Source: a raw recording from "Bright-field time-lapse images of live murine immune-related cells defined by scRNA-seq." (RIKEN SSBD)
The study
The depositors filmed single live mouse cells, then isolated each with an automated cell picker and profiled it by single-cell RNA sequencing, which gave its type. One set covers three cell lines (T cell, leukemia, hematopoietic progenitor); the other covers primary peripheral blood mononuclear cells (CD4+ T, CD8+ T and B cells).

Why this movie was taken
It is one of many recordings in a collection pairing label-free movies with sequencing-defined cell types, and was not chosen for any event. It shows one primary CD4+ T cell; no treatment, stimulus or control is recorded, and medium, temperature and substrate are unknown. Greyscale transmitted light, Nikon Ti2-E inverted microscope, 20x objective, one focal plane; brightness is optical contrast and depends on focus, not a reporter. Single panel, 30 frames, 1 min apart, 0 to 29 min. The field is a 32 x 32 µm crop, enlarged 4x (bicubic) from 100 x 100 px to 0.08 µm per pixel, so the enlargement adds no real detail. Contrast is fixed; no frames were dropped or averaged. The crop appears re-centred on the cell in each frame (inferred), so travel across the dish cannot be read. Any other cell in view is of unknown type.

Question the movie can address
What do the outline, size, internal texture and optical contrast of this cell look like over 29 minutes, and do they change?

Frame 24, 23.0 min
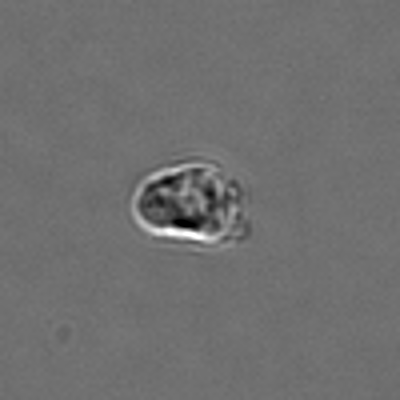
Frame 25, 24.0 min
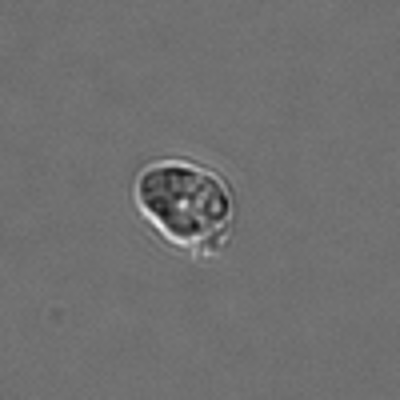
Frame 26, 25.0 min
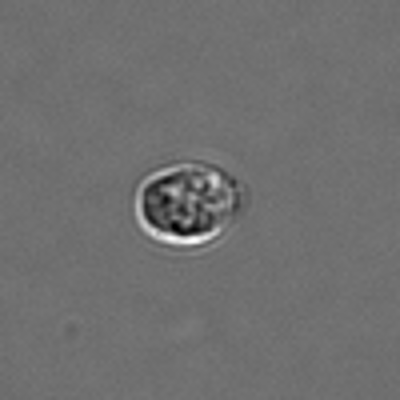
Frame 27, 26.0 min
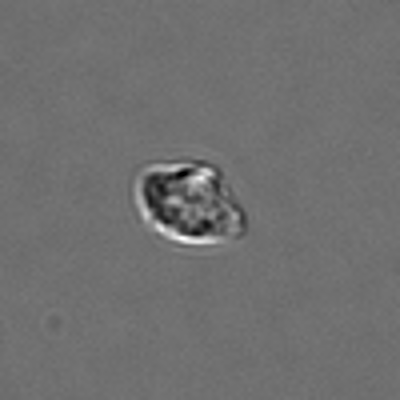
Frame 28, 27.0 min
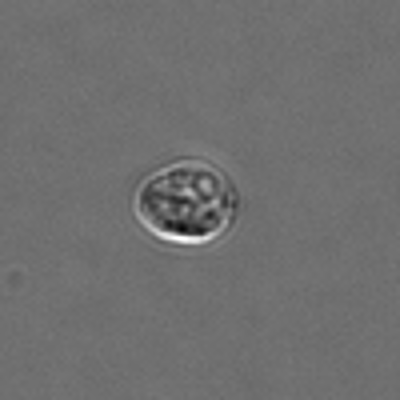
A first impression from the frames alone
The T cell rocks back and forth in place while its outline is most irregular, as if briefly tethered. Seen: onward travel almost stops from 23 to 26 min. The long axis alternates between roughly level (23, 25, 27 min) and slanted toward the lower-forward side (24, 26 min). By the notes' measurements the centre steps about 1.5 µm forward, 1.6 µm back and 1.5 µm forward over the same minutes. Escape at 27 min comes as the margin becomes smoother. Inference: a cell carried by steady drift should not step backward, so a point attachment, perhaps made by the fringe, could act as a pivot. The fringe would then serve as a brake or probe rather than a motor. Only about two alternations are present, at the sampling limit, so the true rhythm could be faster or absent.

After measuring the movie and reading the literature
A travelling T cell pauses and slips back
A mouse T cell that was travelling across the camera view stalled for about three minutes and slipped back less than 2 micrometres before going on; two of four other T cells checked show a back-step at least this large, and nothing here shows that the cell was tethered.

The decisive tests are missing: contact with the dish was not imaged, sampling is once a minute, and no proven dish-fixed mark or same-field neighbour is available. What follows concerns one event in one cell.

A primary mouse CD4+ T cell travels about 130 µm in half an hour, at a median 4.2 µm/min. Between 23 and 26 min it stalls: the body moves +0.3,+1.4, then -1.3,-1.2, then +1.6,+0.6 µm, whether or not projections are counted. The background pattern gives the same shifts, so the re-centred crop did not create the step. That pattern is fixed to the camera, and the particle might be too, so stage jitter is unlikely but not excluded; a B cell with no net travel makes steps up to 2.8 µm.

The tether reading is not supported. The stall is not tied to an irregular outline: the cell also stalled at 0-3 min while smooth, and took large steps with spikes; speed and solidity are unrelated. The axis alternation is reproducible, but five random values do this 27% of the time. One measurement favours a pivot: the computed rotation centres cluster more tightly than random axes usually give (P 0.06). It is post hoc, fails in this cell's other slow spell and in four windows of other T cells, and appears in several windows of the B cell. The centres also lie on the rear or lower side of the body, not at the fringe. A brief attachment somewhere cannot be ruled out; one made by the fringe has no positive evidence.

Back-steps of this size occur in 2 of 4 other T cells, up to 5 µm. In one, the body moved left as a process appeared on its right, which suggests recoil during protrusion; this mechanism is inferred. Whether the cell propels itself is also open. The fringe tends to face travel here (mean cosine 0.71), but not consistently in the other cells. Projections sit on the right of the frame in three CD4+ movies, which may be partly optical, and all five travelling cells go to the lower right, so drift may contribute.

Intermittent T cell movement is well described: alternating adhesion, spontaneous pauses, stop phases with rearward centroid movement, and pivoting lymphocytes. No source paper was found. An ordinary pause is the best account, at about 65%; nothing new is established.

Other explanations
(1) Transient attachment or pivot of any kind (about 15%). For: the three rigid-rotation centres scatter by only 0.9 µm; random axes with the same steps do as well 6% of the time. Against: one post hoc event; absent from the cell's other slow spell and 4 windows in other T cells; similarly tight values in several of 23 overlapping windows of the B cell; the centres lie 2-3 µm from the body centre on its rear or lower side, not at the forward fringe; the axis is one of shape, not proven body rotation. (2) Passive drift with varying flow (about 10%). For: shared lower-right direction in five of five travelling cells. Against: the same-plate movie has no back-step in that interval and its steps are uncorrelated (r -0.32 and -0.05), if filmed together, which the record does not say. (3) Stage or registration jitter (about 10%). For: the B cell's steps reach 2.8 µm and the particle may be an optical speck. Against: no shared jitter with the same-plate movie; if the particle is debris, error is about 0.1 µm; a debris spot in plate6_15 held its camera position to 0.2-0.3 raw px in four detections. (4) Crop or segmentation artefact: re-centring is removed by registration, whole-pixel rounding is at most about 0.16 µm per axis, and four masks agree, so neither produces the back-step. One-minute sampling can create or hide the apparent rhythm, and a 2D view cannot separate tilting from turning.

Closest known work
Nearest: PMC10562802 (passages opened), naive T cells on ICAM-1 alternate between adherent (14.2 µm/min) and non-adherent (6.2 µm/min) states. Same: intermittent movement of primary T cells. Differs: coated channels, chemokine, contact measured; no back-step in the passages read. PMC5747518 (passages opened): spontaneous T cell pauses below 2 µm/min, fraction 0.12 in controls of one experiment; here 5 of 29 steps. Differs: confinement, calcium signals. PMC8880896 (passages opened): model of floating, stepping and pivoting lymphocytes, citing B cells pivoting about an adhesive area; the tether idea is already in print. Differs: sustained attachment, simulation. PMC9090490 (passages opened): stop mode of cytotoxic T cells with centroid oscillation toward the uropod. Differs: 3D collagen, faster sampling. PMC5980085 (passages opened): back-and-forth motion of fibroblasts by extension and contraction. PMC2994845 (passages opened): LFA-1 adhesions released at the T cell rear. Left as new: nothing established; a fringe-made brake would be new but is untested.

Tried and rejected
Back-step vanishing without projections: no, it stays. Speed against solidity: no relation in any of six movies; speed rises with aspect ratio in plate7_3 (rho 0.62) and plate6_15 (0.41), uncorrected for multiple tests, not here. Zigzag against random order: 27%. Pivot clustering against random axes: P 0.06 here, 0.95 in this cell's other slow spell, 0.62-0.81 in other CD4+ windows, 0.00-1.0 across B cell windows; I had first called the clustering built in, and this test does not support that. Shared stage motion with the same-plate movie: uncorrelated. Background pattern as a dish marker: rejected, it is camera-fixed. Particle as a camera speck: could not be settled. Fringe as a predictor of the next step: mean cosine 0.51, against 0.57 for the previous step and 0.71 for net travel, so no added prediction. My first count of repeats (3 of 5) included steps within noise and is now 2 of 5.

